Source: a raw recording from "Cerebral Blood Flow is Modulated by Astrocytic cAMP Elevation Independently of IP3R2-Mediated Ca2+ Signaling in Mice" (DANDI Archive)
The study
The authors express bPAC, a bacterial enzyme that makes cAMP under blue light, in mouse cortical astrocytes by AAV. They image astrocyte cAMP, astrocyte calcium or labelled plasma to ask whether raised astrocyte cAMP changes vessel diameter, and whether this needs calcium release through IP3R2.

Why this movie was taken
It is one of several recordings of bPAC mice given a 25 ms blue pulse; controls, IP3R2 knockouts, startle and whisker stimulation serve as comparisons. Male C57BL/6j, 11 weeks, ketamine-xylazine; somatosensory cortex from above, one-photon macroscope. Left: Pink Flamindo fluorescence in astrocytes (brighter as cAMP rises; vessels dark, single cells unresolved). Right: smoothed change from the first 18 s, mid-grey none, white +4%, black -4%. Blood volume, movement and bleaching also alter brightness; neither motion nor bleaching is corrected. The clip is an excerpt, 0 to 119.2 s, 150 frames 0.8 s apart, each averaging 4 raw frames. The pulse is expected at about 19 s, inferred from other recordings; it is not stored or clearly visible. Scale not recorded. Not chosen for content; it may be uneventful.

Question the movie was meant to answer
Does astrocyte cAMP signal change after a brief blue pulse and, if so, when, where and in which direction?

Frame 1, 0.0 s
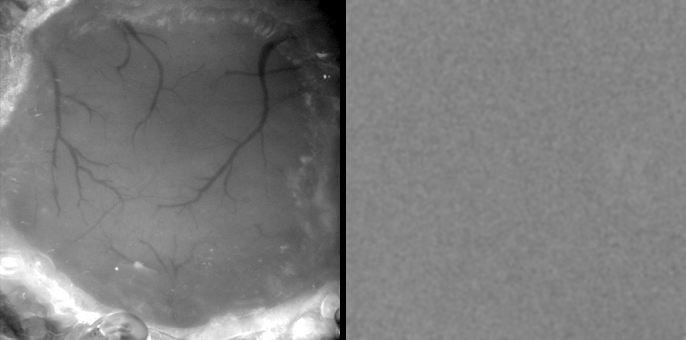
Cortical astrocytes are filmed here from above as a continuous sheet: their fine processes wrap synapses, and their endfeet ensheathe the vessels that feed the tissue. Pink Flamindo in their cytosol brightens when it binds cAMP, so the diffuse glow between vessels is the summed signal of many unresolved astrocytes. The branching pial vessels stand out dark, mainly because haemoglobin absorbs light and blood carries no sensor.

Astrocyte cAMP normally reflects a balance between adenylyl cyclases, driven for example by noradrenaline acting on β-adrenergic receptors, and phosphodiesterases that break it down. In other work, bPAC switches on within a fraction of a second under blue light and stays active for some seconds afterwards, so even a 25 ms pulse could produce a cAMP rise that outlasts the light. The experiment asks whether it does, and what raised cAMP does to vessels.

The astrocytes are now in their unstimulated state under ketamine-xylazine, which probably keeps noradrenergic drive low. The change map is almost uniformly mid-grey, in the close-up too, with only fine noise and no vessel-shaped or patchy pattern, so sensor signal sits near its baseline average everywhere. That gives relative change only, not the resting cAMP concentration, and blood volume could also shift this brightness.

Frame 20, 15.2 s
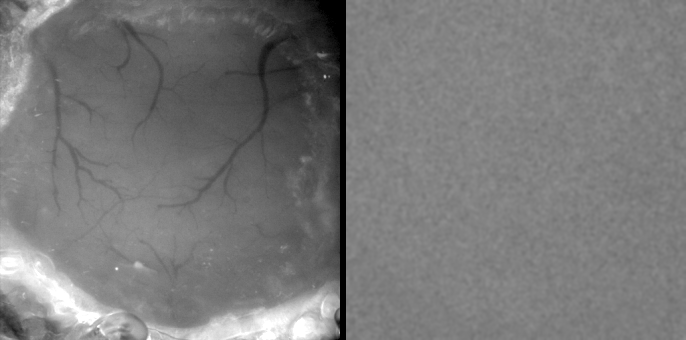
The astrocytes hold their resting cAMP level through the pre-pulse period, with production and breakdown apparently in balance under anaesthesia. Pink Flamindo signal stays within about a quarter of a percent of baseline across the cortex, and no patch, spreading front or vessel-shaped pattern emerges. A faint field-wide dimming, deepest near 10.4 s at about 0.2%, has reversed by 15.2 s. The bony margin, which should hold little or no astrocyte sensor, dims at the same time, so illumination or another shared influence explains it better than a fall in astrocyte cAMP; a small blood-volume change in cortex could add to it.

Beneath this fluctuation both cortex and bone lose brightness slowly, roughly 0.02% per second, as expected of bleaching or lamp drift. The pial vessels keep their course and calibre, so there is no sign of a large spontaneous dilation or constriction. With the blue pulse expected about 4 s from now, bPAC should have only its low dark activity. This stretch sets the drift that any later response must exceed, although it is itself part of the baseline average, so staying near zero is partly built in.

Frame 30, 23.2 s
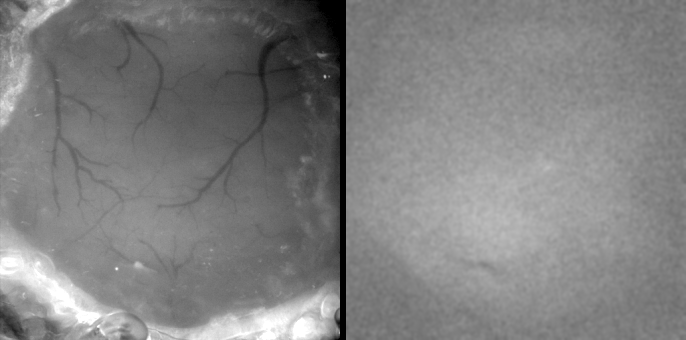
The cortical astrocytes are probably now raising cAMP. Pink Flamindo signal begins to lift at 19.2 s, is clear by 20.0 to 20.8 s, and reaches roughly +1.3 to +1.5% in the brightest cortex by 21.6 to 23.2 s, with most of the climb already made. The onset fits the expected pulse. A rise that builds for seconds after a 25 ms flash fits cAMP accumulating faster than phosphodiesterases remove it, rather than stray blue light; blue-light photoswitching in a related mApple-based sensor fades over hundreds of milliseconds [PMC11095934].

The rise is broad, strongest in the cortex between the ends of the large vessels and the small branching vessels near the bone, about half as strong in lowest cortex and about a quarter as strong in upper cortex. Most of the cortex reaches half its rise within about half a second, so it brightens in place rather than travelling: many astrocytes probably respond together, graded by light dose or bPAC and sensor expression. Surrounding bone changes little, which argues against a uniform lamp shift.

Reduced blood volume could also brighten tissue, but the large pial vessels keep their width. The small dark streak is an elongated bright speck that brightens less than the tissue around it, so it probably carries fluorescence that does not come from the sensor.

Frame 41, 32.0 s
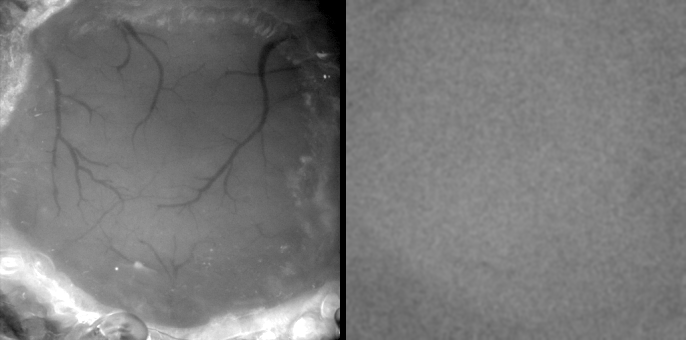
The astrocytes' response has peaked and is now reversing: cAMP is probably being removed faster than it is made. Pink Flamindo signal holds near its maximum, about +1.5% in the brightest cortex, until 24.8 s, is falling by 26.4 s, and is only about 0.3% above the baseline average by 32.0 s. The brightest region fades in place, with no retreating front, as expected if many astrocytes clear cAMP in parallel through phosphodiesterases while bPAC activity wanes.

Part of that fall is not cAMP, because the bony margin loses about 0.3% over the same seconds. Measured against the margin, the cortical excess has halved by about 30 s, some 6 to 7 s after its peak, and more than a third of it remains at 32.0 s. This pace is close to the decay of bPAC itself, whose activity after light falls with a time constant of about 10 s in oocyte extract [PMC8522238]. The fading enzyme may therefore set the pace, with phosphodiesterases clearing cAMP promptly behind it.

No pial vessel measurably widens, but diffuse capillary or arteriolar filling would go unresolved here and could still hide some raised cAMP, so brightness near baseline does not prove that cAMP is back at rest.

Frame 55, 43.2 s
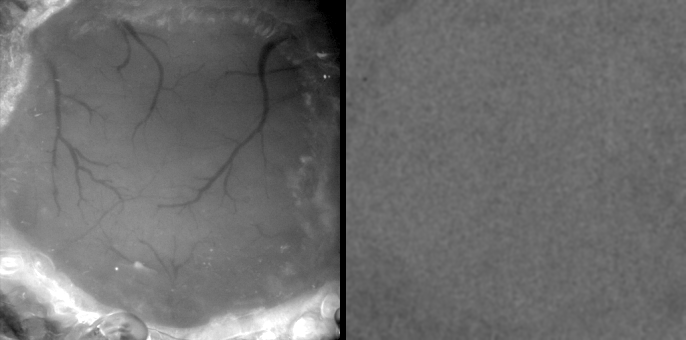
The astrocytes are finishing their cAMP response, and what remains is mostly a slow, shared loss of brightness. Pink Flamindo signal in central cortex drops below the baseline average by 33.6 s, changes little until 37.6 s, then sinks to roughly 0.7% below by 43.2 s.

Being below baseline does not yet mean that the extra cAMP is gone. The bony margin has fallen further, so the most responsive cortex still stands about 0.3% above it, relative to before the pulse, from 33.6 to 37.6 s. That excess shrinks to little or nothing between about 39 and 43 s, as expected if the last of the extra cAMP is broken down some 20 s after the rise began. The darkening shared with the margin points to bleaching or illumination drift beneath it.

An undershoot of astrocyte cAMP is possible, since protein kinase A can activate long-form PDE4 phosphodiesterases [PMC4346272], but cortex and margin end this interval almost equal, so none is shown. Slowly increasing microvascular blood volume could also dim the cortex. The large pial vessels keep their calibre, giving no evidence of large-vessel dilation.

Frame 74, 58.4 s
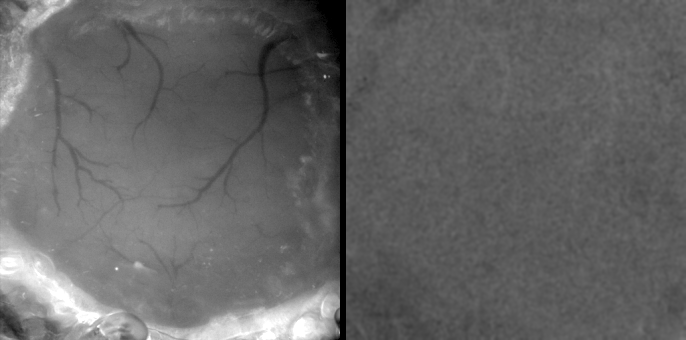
The astrocytes show no second cAMP response; Pink Flamindo signal instead keeps sinking slowly. It holds at about 0.7% below baseline until 48.0 s, then dims to roughly 1.2% below by 58.4 s. The cortex and the bony margin darken together at about 0.02% per second, the same pace as before the pulse, so bleaching or illumination drift accounts for most of the loss. Only the bone near one lower corner is clearly darker than cortex. Lower cortex falls somewhat more than upper cortex, which could reflect faster bleaching where the sensor contributes more light, a small cAMP undershoot or more microvascular blood.

Faint lighter traces, about 0.1% above their surroundings, now follow the upper pial vessels, meaning that these vessels dim less than the tissue around them. This may simply be because blood carries no sensor to bleach or lose cAMP; slight narrowing could do the same. Dilation of these vessels would be expected to darken them instead, and their measured calibre is essentially unchanged.

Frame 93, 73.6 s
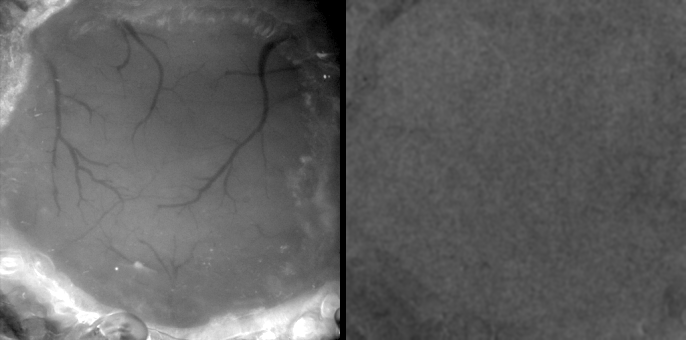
The astrocytes give no new cAMP response in this interval. Pink Flamindo signal sinks only slightly further, from about 1.2% below baseline to roughly 1.4%, with small ups and downs, including a brighter moment at 65.6 s. Lower cortex remains a little dimmer than upper cortex, while one lower bony corner stays darkest, so the pattern is still mainly shared bleaching or illumination drift. Stronger bleaching of sensor, a small cAMP undershoot or more microvascular blood in the lower cortex could be added to it, but cannot be separated.

The lighter traces along the large pial vessels persist throughout, weakest at 65.6 and 73.6 s and clearer at 60.8 and 68.8 s. The vessel trees wax and wane partly together, so one shared influence probably acts on all of them, such as pulsing blood content, weak vasomotion or focus. Sideways brain movement is less likely, as it amounts to under 1% of a vessel's width. Calibre shows no clear change, so sustained constriction is not supported. If bPAC's extra cAMP has been cleared, as seems likely, this is what a single, short-lived response would leave behind.

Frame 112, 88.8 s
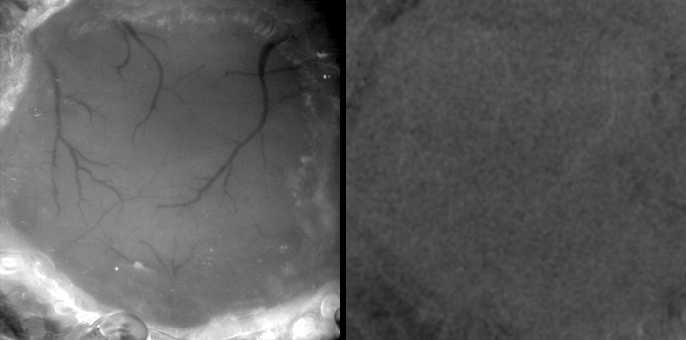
The astrocytes remain without a second cAMP response about 70 s after the expected pulse. Pink Flamindo signal drifts from roughly 1.4% to a little over 1.7% below baseline, but rises and dips on the way, so the net loss is barely larger than its fluctuation. Lower cortex stays slightly dimmer than upper cortex and the bony margin dims too, which again favours bleaching or illumination drift over a late, selective fall in astrocyte cAMP.

The large pial vessels stand out as lighter traces most clearly at 78.4 and 81.6 s, weaken by 84.0 s and partly return afterwards, without clear calibre change.

A thin darker line crosses just above the fork of one large vessel and is well established by about 76 s. It follows a very fine side vessel, barely visible before, on both sides of the large one. It stays about 0.2 to 0.3% darker than nearby tissue and does not flicker like the lighter traces, so it probably marks a small vessel holding more blood, by dilation or denser red-cell filling. Tissue displacement would instead pair light and dark edges along the large vessels. Nothing here ties this local event to the earlier cAMP rise.

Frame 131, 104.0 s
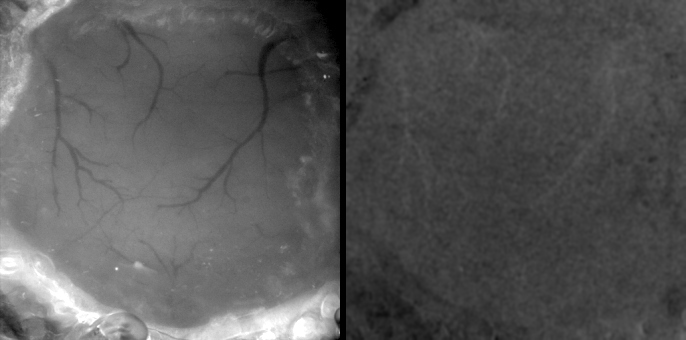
The astrocytes show no renewed cAMP response about 85 s after the expected pulse. Pink Flamindo signal holds near 1.9% below baseline until about 99 s, then slips a little, ending around 2.1% below. Lower cortex stays slightly dimmer than upper cortex and one bony corner darkest, so bleaching or illumination drift still explains most of the loss. A lasting cAMP undershoot seems less likely, since the signal keeps falling rather than recovering, but it cannot be excluded.

The large pial vessels appear as lighter traces throughout, clearer at 91.2 and 96.0 s, fainter at 93.6 and 99.2 s, and strong again at 104.0 s along several vessel trees. Rapid fluctuation without clear calibre change fits pulsing blood content, weak vasomotion or focus better than a slow, astrocyte-driven constriction. The vessels' smaller share of sensor light may add to the contrast as the surrounding tissue dims.

The fine side vessel crossing above the fork of one large vessel stays darker than its surroundings through 104.0 s, so this small vessel probably still holds extra blood. Vascular change here is therefore local; the large vessels show no sustained dilation or constriction.

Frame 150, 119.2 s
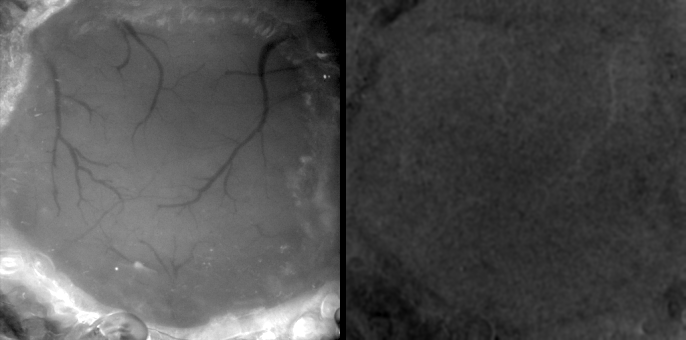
The astrocytes end the recording without a second cAMP response, about 100 s after the expected pulse. Pink Flamindo signal is marginally higher at 106.4 s, sinks to its lowest level near 116 s, almost 2.9% below baseline in the most responsive cortex, and recovers to about 2.6% by 119.2 s. The bony margin makes the same late dip, so most of it is shared rather than a cAMP fall. The cortex that responded most has lost most brightness since the response ended, which could be stronger bleaching of sensor, slightly lower cAMP or more microvascular blood.

The fine side vessel near the fork of one large vessel loses its extra darkness quite abruptly around 107 s, as if its added blood had drained, ending a local episode of tens of seconds. The lighter traces of the large pial vessels fade sharply from 116.8 s and return by 119.2 s mainly along the largest tree. Their calibre stays within a few percent, so the movie shows no sustained large-vessel response.

Overall, the evidence favours one brief, broad rise in astrocyte cAMP from about 19 s, peaking near 1.5% in its strongest region and gone about 20 s after it began. Attributing it to bPAC rests on the inferred pulse time and needs control recordings.

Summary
Cortical astrocytes set their cAMP by balancing adenylyl cyclases against phosphodiesterases, and light-activated bPAC adds a further source. Pink Flamindo reports the summed cAMP of many unresolved astrocytes, while blood in the pial vessels absorbs light. From 0 to about 18 s the signal stayed near baseline, partly by construction, while sinking about 0.02% per second. It began lifting at 19.2 s, was clear by 20.8 s, and peaked at about +1.5% in the brightest cortex at 23 to 25 s. It was falling by 26.4 s and dropped below baseline by 33.6 s. Because the bony margin was sinking too, the cortical excess over it lasted longer: half was gone by about 30 s and nearly all by about 40 s. The rise brightened in place across much of the cortex, most of it within about half a second, as expected if many astrocytes make and clear cAMP in parallel. No second rise followed. The signal sank, with small fluctuations, to about 2.6% below baseline by the end, at the same pace as before the pulse and in bone as well as cortex, so bleaching or illumination drift probably explains most of it. The large pial vessels showed no sustained change in calibre; one fine side vessel darkened for tens of seconds and cleared near 107 s.

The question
The movie answers this partly. Astrocyte cAMP signal probably increases, starting at 19.2 s, peaking around 23 to 25 s and returning to rest by about 40 s once shared drift is allowed for. The increase is broad, strongest in central to lower cortex and weaker toward the margins; the 23.2 s frame shows it best, against 0.0 s. Direction and timing of the brightening are clear, and another recording of this mouse and three of other bPAC mice show a similar rise of about 1% peaking at the same time, so it is unlikely to be spontaneous. Its cause is less certain, because the pulse time is inferred and reduced blood volume could also brighten tissue. The later decline (58.4, 88.8 and 119.2 s) cannot be read as a cAMP fall, since drift is uncorrected. Without mice carrying Pink Flamindo but no bPAC, the rise cannot be assigned to bPAC.

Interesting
1. The cAMP signal halves 6 to 7 s after its peak, close to the decay of bPAC, whose activity falls with a time constant of about 10 s in oocyte extract [PMC8522238]. The fading enzyme may therefore set the pace, with phosphodiesterases following promptly. Growing blood volume could still hide lingering cAMP. Confidence in the speed is moderate, in the cause low. Test with a phosphodiesterase inhibitor and simultaneous haemoglobin imaging.

2. The response climbs over 2 to 4 s and is uneven across cortex. The slow climb favours cAMP build-up over direct blue-light photoswitching, which in a related mApple-based sensor fades over hundreds of milliseconds [PMC11095934]; blue light alone changed Pink Flamindo little in cultured cells [PMC5544736]. The gradient probably reflects light dose or expression, less likely regional astrocyte differences. Confidence is moderate; test with sensor-only mice, dose mapping and histology.

3. Small vascular changes appear late. Large pial vessels become about 0.1 to 0.2% lighter than surrounding tissue (88.8 and 104.0 s), perhaps because they lose less sensor light; sideways movement is too small to explain much, and narrowing is at most a few percent. A fine side vessel darkens, clearly by 76 s, and clears abruptly near 107 s, probably by holding more blood. Confidence in both patterns is good, in any link to cAMP low. Test with labelled plasma and no-pulse recordings.

